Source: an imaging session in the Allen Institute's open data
# The signal of a rare grating is already enlarged when it reaches the dendrite

A neuron in visual cortex could respond strongly to a rare event for two reasons. It might receive ordinary input and amplify it, or the input might arrive already enlarged. This recording of 133 input sites on dendrites in one mouse shows enlarged input. Rare gratings evoked 1.8 to 3.6 times the summed signal they evoked in a varied sequence, and one evoked six times more than when it was repeated. The inputs that normally report a grating roughly doubled their response, and a weaker signal spread to sites that normally stay quiet. No fixed set of "surprise" inputs appeared, and an omitted grating evoked nothing detectable.

The session also holds an oddity. At 34 minutes, in the middle of a run, some inputs switched on, others fell quiet, and several changed their timing by up to a fifth of a second. The change lasted, yet the summed input hardly moved.

## The system and the experiment

A cortical neuron collects thousands of excitatory synapses, each of which can release glutamate when its parent axon fires. A fluorescent glutamate sensor on the dendrite can report release at single synapses (Aggarwal and colleagues, 2023). Such a signal shows what the cell is being told, before it combines the messages into spikes.

Here a fast two-photon microscope, SLAP2, followed dendrites in two planes for 66 minutes in a seven-month-old male mouse injected in the left visual cortex. The records name neither the sensor nor the cell type or depth. The signals are small spots that flash for about 40 ms, so I take them to be glutamate. One plane holds 48 sites on scattered segments. The other holds 85 on branches that radiate from a common centre, as the basal dendrites of a pyramidal cell do. The two planes may show one neuron, but that is unproven, and its output was not recorded.

The mouse was free to run on a wheel while a drifting grating appeared for 0.37 s every 0.7 s. In three mixed blocks, 15 directions and a blank were equally likely. Between these came two 18-minute oddball blocks, in which one grating, the standard, made up 94% of presentations. The standard was 0° in the first and 90° in the second. Two other gratings and an omission each made up 2%. Small patches mapped receptive fields at the end. Gaps in imaging cost 40% of the second oddball block.

A response below is the mean rise in fluorescence from 0.1 to 0.55 s after the stimulus command, as a percentage of baseline. "Summed input" is that response averaged over sites. Latencies include an unmeasured screen delay.

## Diverse inputs add up to one preferred axis

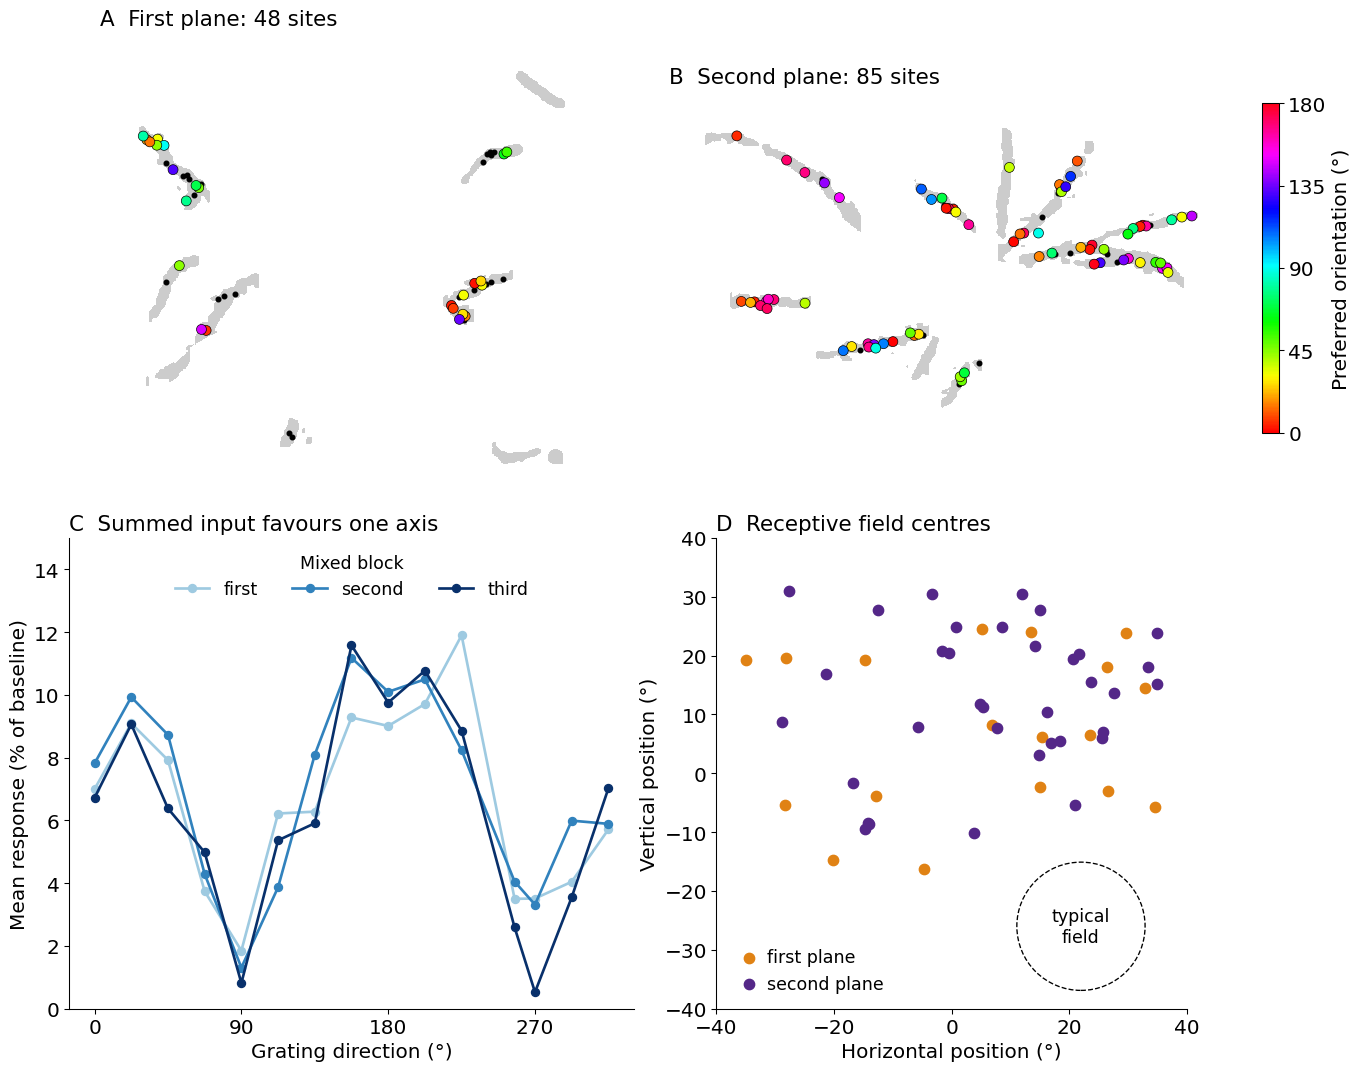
Nearly every site, 130 of 133, distinguished grating directions better than chance. Tuning was clear at 95, meaning that direction explained over 5% of their trial-to-trial variance; these are coloured in panels A and B. Together the sites identified which of 15 directions had appeared on 79% of held-out trials, against 7% by chance.

All orientations were represented, but unequally. Forty clearly tuned sites preferred orientations within 22.5° of 0°, and only 15 lay as close to 90°. Summed input was 8.3% for the 0° axis and 2.1% for the 90° axis. The bias was there before any standard had been repeated and stayed all session (panel C). The two oddball blocks therefore differed in kind: one repeated an orientation these dendrites favour, and the other repeated their weakest.

The inputs agreed much less about place. Among 53 sites with a compact receptive field, the typical field was 22° wide, close to the size of the probe. Yet two field centres lay a median of 28° apart (panel D). The same site mapped twice differed by a median of about 5°. These dendrites seem to gather small views from a wide territory, perhaps through long horizontal or feedback axons.

The radiating branches had the larger share of clearly tuned sites, 71 of 85 against 24 of 48, partly because the other plane was dimmer and noisier. Their summed input also reached half height sooner, at 175 ms against 230 ms. That would fit basal dendrites receiving more direct visual drive than apical ones, though the anatomy is a guess.

Neighbours on a branch were not especially alike. Sites that almost overlapped had similar tuning curves (correlation 0.78), most likely because they shared light or glutamate. Just beyond one site-width the correlation was about 0.1, the same as between distant sites. This fits earlier reports that mouse dendrites, unlike ferret dendrites, show little local clustering by orientation (discussed by Kirchner and Gjorgjieva, 2021).

## Rare gratings double or triple the input

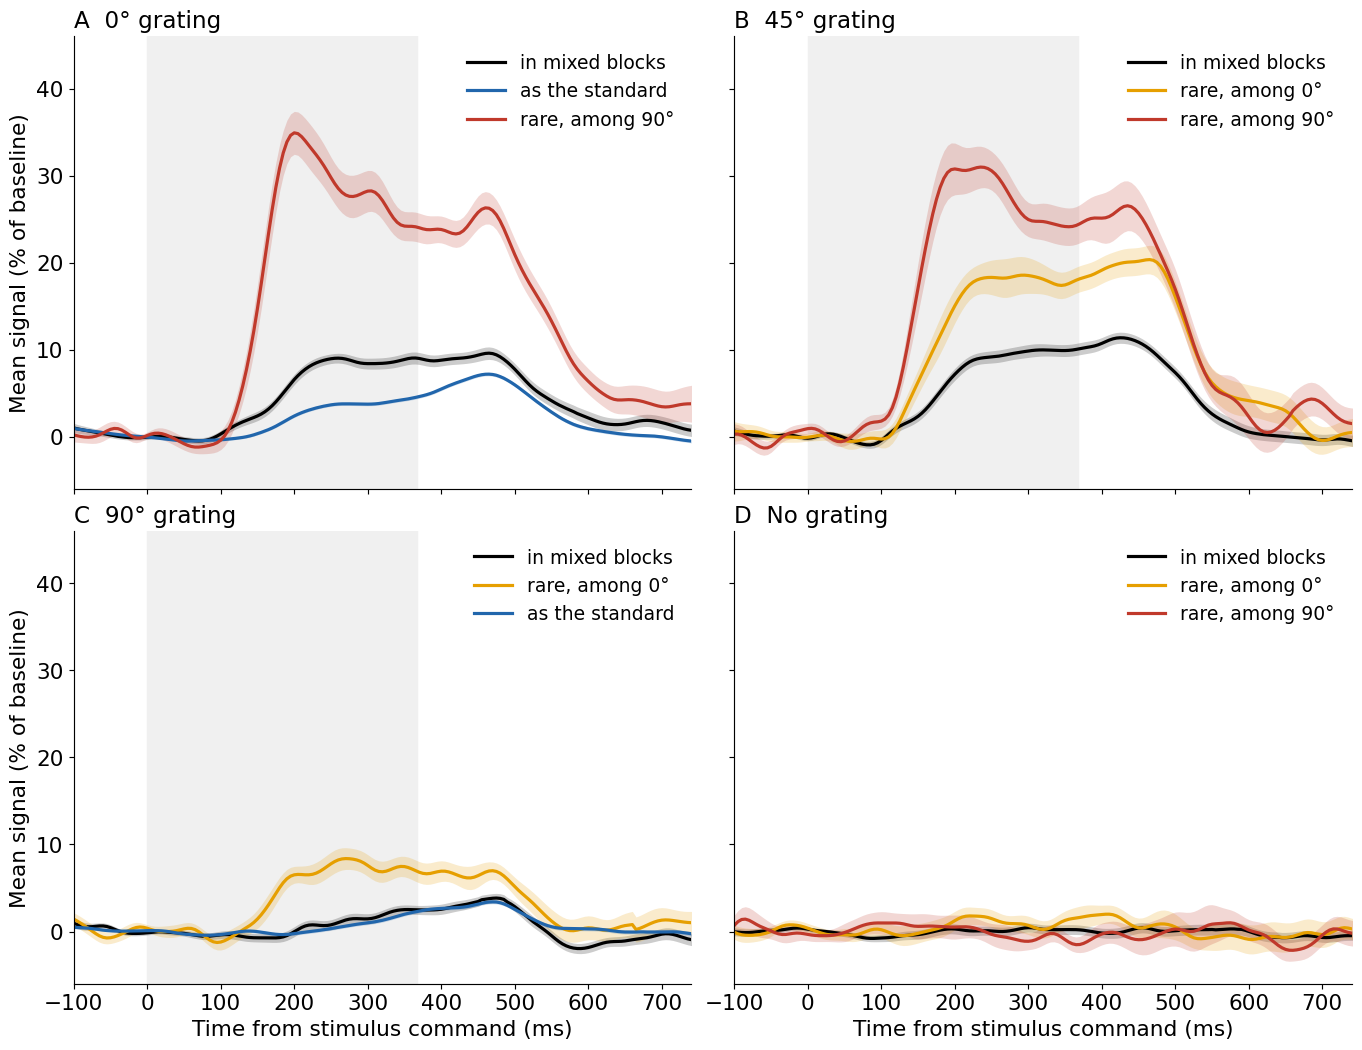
The 0° grating evoked 3.8% as the standard, about 7% in mixed blocks, and 23% when it was rare (panel A). Repetition thus halved this input, and rarity more than tripled it. The weak summed response to 90° barely changed with repetition, from 1.5% to 1.2% (panel C).

All four rare gratings exceeded their mixed-block responses from the same part of the session. Among 90° standards, the 0° grating was 3.6 times larger (95% interval 2.8 to 4.8) and the 45° grating 3.2 times larger (2.5 to 4.4). Among 0° standards, the 45° grating was 1.8 times larger (1.5 to 2.3) and the 90° grating 3.1 times larger (1.8 to 6.0). Each estimate rests on 19 to 29 rare presentations. Each rare grating significantly enhanced about a third of all sites in the second oddball block, but a tenth or fewer in the first.

The enhancement came early. The extra signal reached half height at 150 to 170 ms, no later than the ordinary response. Among 90° standards, the whole response rose 35 to 65 ms sooner than usual. A verdict computed elsewhere after the grating appeared should have added a late wave. The timing suggests instead that the preceding standards had already set the circuit's sensitivity.

Movement does not explain the effect: with the mouse still, the ratios were 1.6 to 3.8. It appeared in both planes and survived counting overlapping sites only once. Large input also did not follow from surprise alone. A rare 90° grating evoked 5.5%, less than an unremarkable 0° grating in a mixed block. A cell that simply summed these synapses would confuse a rare poor stimulus with an ordinary good one.

## The usual inputs grow, and quiet sites join in

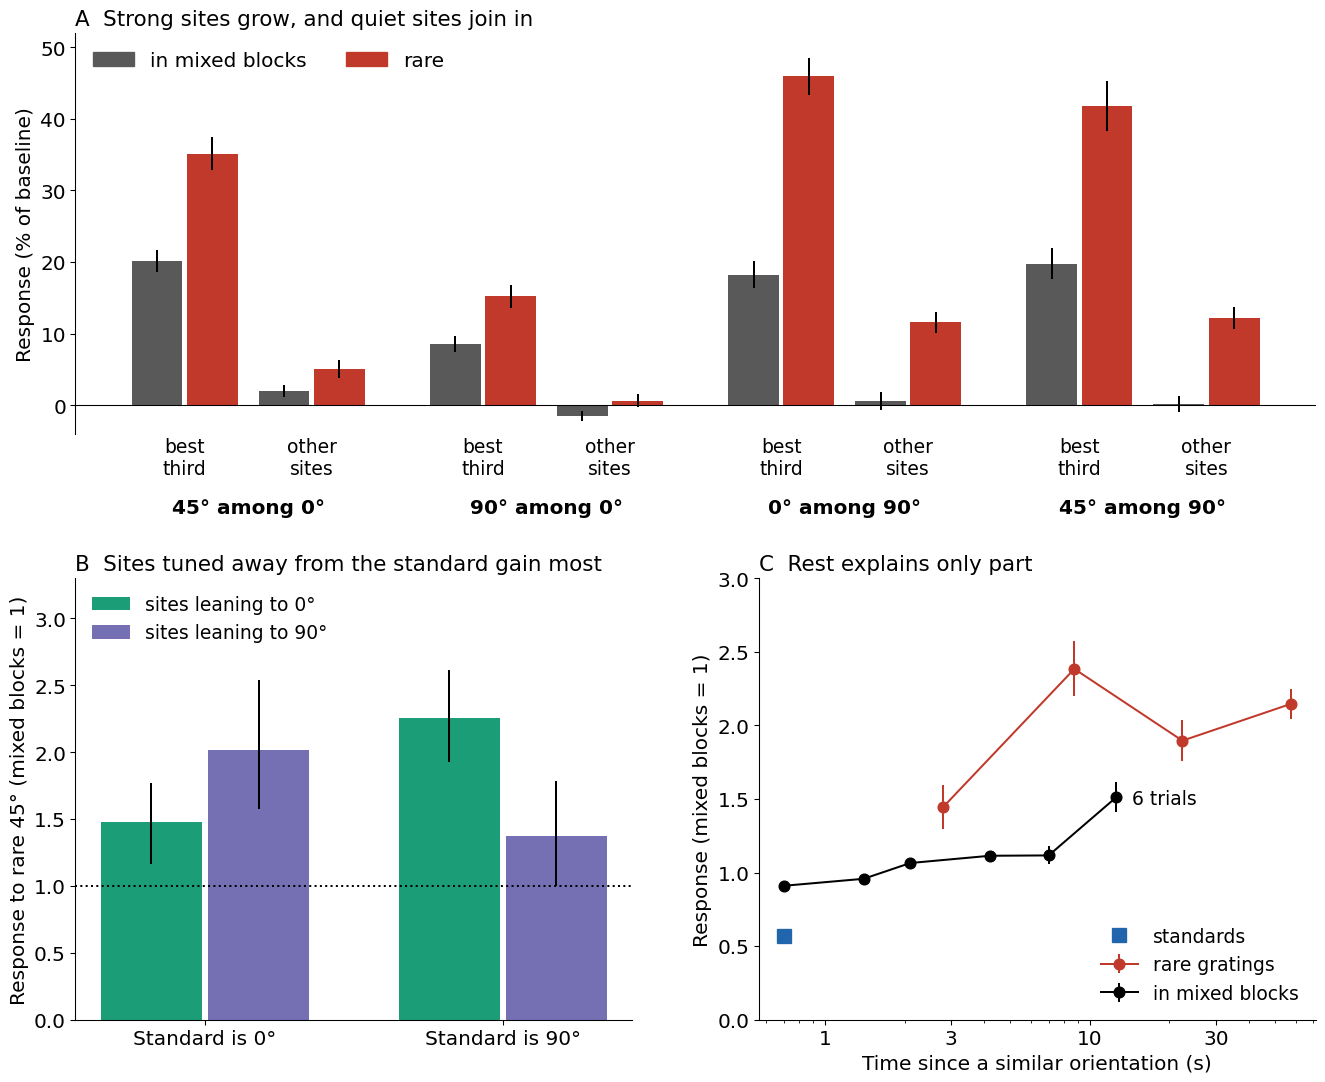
A rare grating kept much of its usual pattern of input. Across sites, responses to a grating when rare correlated at 0.75 to 0.88 with responses to it in mixed blocks. Populations of neurons in mouse visual cortex behave similarly, changing the size of their response with stimulus probability while mostly keeping its pattern (Tring and colleagues, 2023).

The pattern was not simply scaled up, however. The third of sites that normally respond best to a grating grew 1.7 to 2.5-fold and supplied 50 to 70% of the extra signal (panel A). Among 90° standards, the other sites rose from under 1% on average to about 12%, which is why summed input more than tripled. Their parent neurons may normally sit just below threshold for that grating. Glutamate spilling from synapses on other cells could give the same widespread rise.

The standard also shaped which inputs grew. The 45° grating was equally rare and equally far from the standard in both blocks. Some of the sites that respond to it lean towards 0° in their tuning, and others lean towards 90°. With 0° as the standard, sites leaning to 90° grew 2.0-fold, while those leaning to 0° grew 1.5-fold. With 90° as the standard, the order reversed: sites leaning to 0° grew 2.3-fold and the others 1.4-fold (panel B).

The extra response at each site was repeatable within a block, with correlations of 0.71 and 0.59 between halves of the trials. Between blocks it was unrelated (−0.05). Part of that difference may come from the abrupt change described below, but the dependence on tuning remained after allowing for it. These dendrites therefore showed no fixed set of synapses devoted to novelty. Among the inputs a rare grating drives, those least used by the standard gained most.

This may be why the second oddball block was more effective. Repeating 90° spared most tuned inputs, since 67 of the 95 prefer orientations nearer to 0°. The order of blocks was not reversed, however, so time in the session or arousal could also contribute.

## Fast adaptation explains the standard but not the rare grating

The simplest mechanism is that inputs weaken with use and recover with rest. The mixed blocks show such a process. A grating evoked 23% less if the same grating had come just before, and 20% less if it had come two presentations earlier. After about two seconds the loss was near 10% or less. Tring and colleagues found a similarly brief memory in cortical cell bodies.

Extended to the oddball blocks, this fast adaptation predicts a standard response of 0.62 times the mixed-block level, close to the observed 0.57. Here each site is weighted by its usual response to the grating, so quiet sites count for little. For rare gratings it predicts only 1.08, whereas the observed value was 1.95. Matching rest did not close the gap (panel C above). When a similar orientation had last appeared 3.5 to 11 s earlier, 18 rare gratings averaged 1.95 and mixed-block gratings 1.13.

Something slower or more active is needed, and there are signs of slow adaptation. Rare responses were 1.5 after gaps under 6 s and levelled off near 2.1 after longer ones. Even in mixed blocks, the six gratings that followed a gap of over 11 s gave 1.5. The 0° standard faded from 0.61 in its first three minutes to 0.46 in its last three. Mixed blocks show each grating three times as often as a rare one, along with its near neighbours, so they may keep every input partly adapted. Against rest alone, the session's very first grating gave only 1.2, although that is a single trial.

The alternative is that a regular sequence raises the gain of neurons tuned away from the standard. In other mice, suppressing somatostatin interneurons reduced the enhancement of rare stimuli while sparing adaptation to the standard (reviewed by Ross and Hamm, 2020). This session cannot separate that mechanism from slow recovery. If the signal is glutamate, it does place the effect before the dendrite, in the firing of the input neurons or in release from their terminals.

Inputs also differed widely in how much they adapted. Of 52 sites driven by 0°, the median kept 42% of its response as the standard, but 12 kept about 90% or more. One strong input fell from 60% to 10%, while another still gave about 60% after more than 1,200 repeats. The dendrite thus receives a steady report of the stimulus alongside the history-dependent ones.

## An omitted grating evokes nothing detectable

If some inputs carried a prediction of the next grating, or an error when it failed to come, omissions should reveal them. Summed input changed by 0.4 ± 0.6% on 42 omissions, and by 0.0 ± 0.4% on blanks in mixed blocks (mean ± standard error). No single site reliably told the two apart, and no late response appeared.

Eight sites could be mistaken for omission detectors. Gratings suppressed them, so their signal stood about 8 percentage points higher when a standard was left out. But it stood 9 points higher on mixed-block blanks, where no particular grating was due. Their parent neurons are probably active on a blank screen and inhibited by contrast. Whatever memory enlarges rare responses seems to need a visual stimulus to act on.

## At 34 minutes the responses abruptly changed

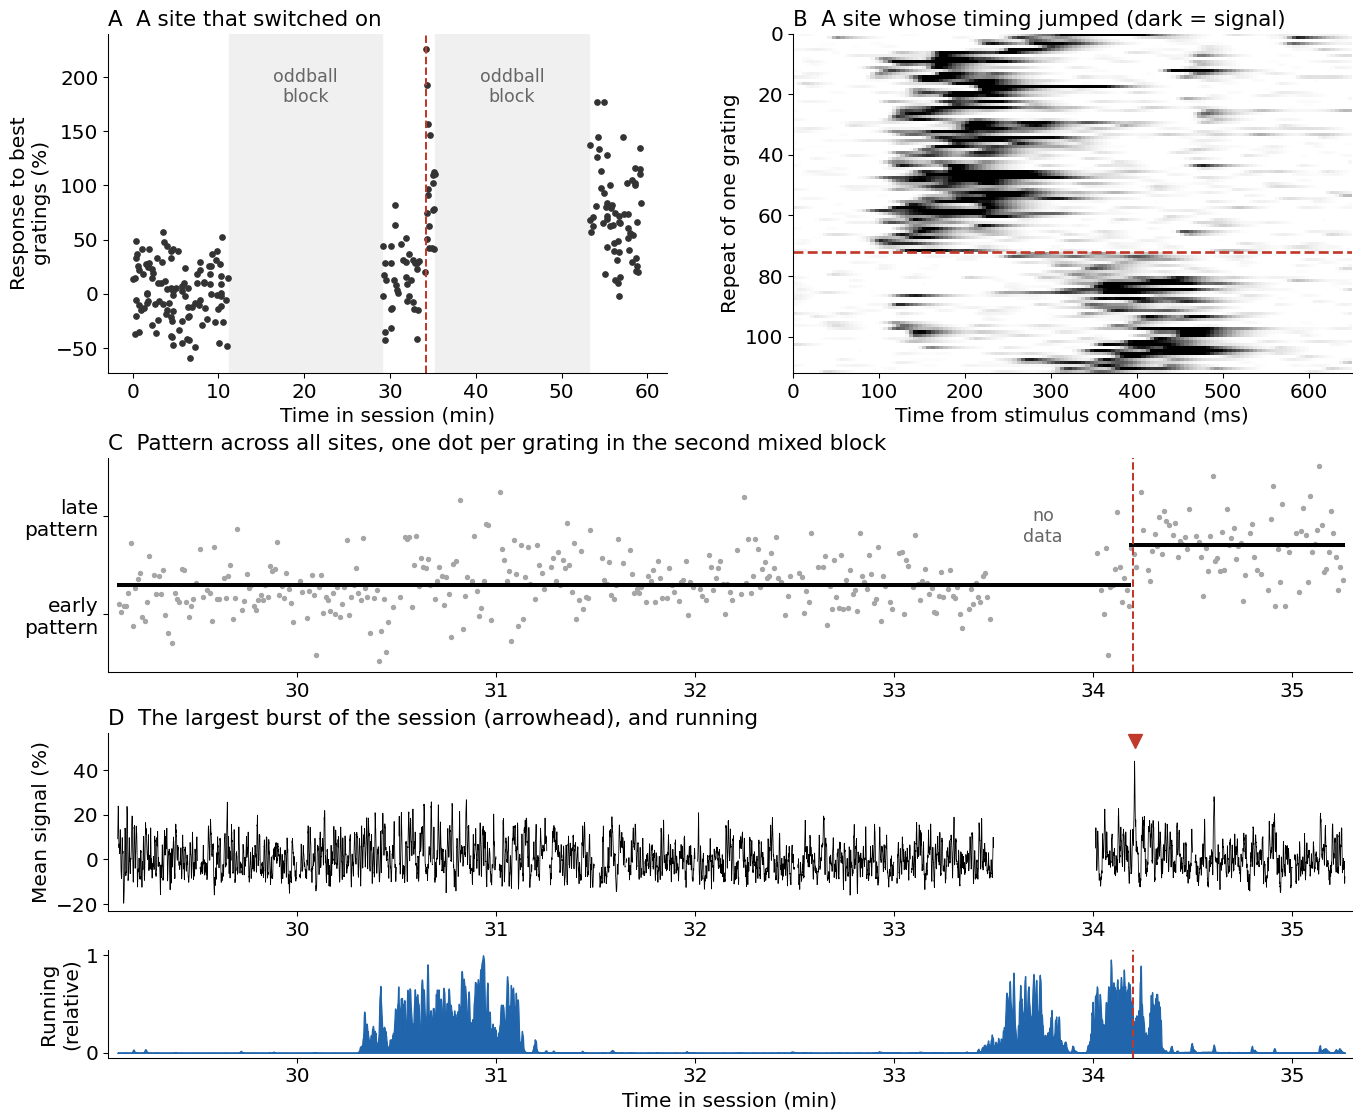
During the second mixed block, with no change in the stimulus sequence, the pattern of input jumped. On a scale where the first mixed block is 0 and the last is 1, it sat near 0.30 for five minutes and then stepped to 0.71 (panel C). The step came about 11 s after a gap in imaging. The two planes, taken separately, placed it within several seconds of each other, though the evidence was weaker in the sparser plane. Within about a second of the step came the largest burst of summed signal in the whole session (panel D).

One site had responded by 2% and then 14% to its best gratings. After the step it responded by 101%, and it still gave 75% twenty minutes later (panel A). Another fell from about 30% to 3% or less. By the last mixed block, 28 of 88 well-driven sites had changed more than twofold, 11 up and 17 down. Only 10 had done so over a similar interval before the step. Summed input barely changed, from 6.7% to 6.2%.

It is tempting to see sudden synaptic plasticity, but response timing suggests a plainer cause. Some inputs are active at one moment in the grating's drift, presumably when a stripe crosses their receptive field. One such site kept its preferred direction but began responding about 200 ms later (panel B). Across the step, 9 of 44 strong responses, at six sites, shifted by over 100 ms, some earlier and some later. Between the two earlier blocks, only 1 of 76 did.

My best guess is that the image moved on the retina, through a lasting change in eye position. At this drift speed, 200 ms corresponds to about 10°. Such a shift would change which stripes each input sees and could move some receptive fields on or off the screen. The eye was not filmed, and too few sites allowed a check that opposite directions shifted in opposite ways.

Running alone is an unlikely cause, since the pattern moved only a quarter as far across an earlier long run, and the new pattern outlasted the run. A slip of focus remains possible for some sites: the one that switched on also became about 30% brighter. However, the resting brightness pattern was nearly the same before and after (correlation 0.98), and across sites brightness changes did not predict response changes. Behaviour is known to contribute to apparent drift in visual responses (Sadeh and Clopath, 2022). Here a large part of an hour's drift happened within seconds.

## The inputs fluctuate almost independently, with one striking pair

With the average stimulus response removed, well-separated sites correlated at only about 0.02 on a 50 ms timescale. The strongest shared fluctuation accounted for 3% of the variance. Imaging noise lowers both numbers, as unreliable release would. Pooling nevertheless exposed a common signal: the averages of the two planes correlated at about 0.4, with no lag, even with the mouse still. If this is shared input rather than background glutamate or tissue motion, a summing dendrite would keep it while averaging away private noise.

One pair stood out from more than 8,500 well-separated pairs. Its two sites lay on different branches, about nine site-widths apart, yet correlated at 0.31. Their flashes coincided with no lag, in a peak about 40 ms wide once the signal's decay is discounted. Their tuning curves matched (0.78), and both resisted adaptation to the standard. One axon contacting two branches is the likeliest explanation, although their noisy receptive field maps agreed only weakly.

## Running raises the input, with no advance warning

The mouse ran during 11% of the full-field presentations. Running increased visual responses by a quarter to a third, much less than rarity did. It also raised the signal between gratings at 62 sites and lowered it at 3. The well-known increase of visual cortical activity with locomotion is therefore present in the input to these dendrites.

Summed input did not build up before movement. Across 48 starts from rest, it was slightly low in the preceding half second (−1.8 ± 0.8%) and rose to 4.6 ± 1.0% in the first quarter second of wheel motion. These inputs, taken together, accompany movement without announcing it. Brain motion could contribute to that quick rise. It is a poorer explanation for the larger visual responses, which more probably reflect arousal acting on the input neurons.

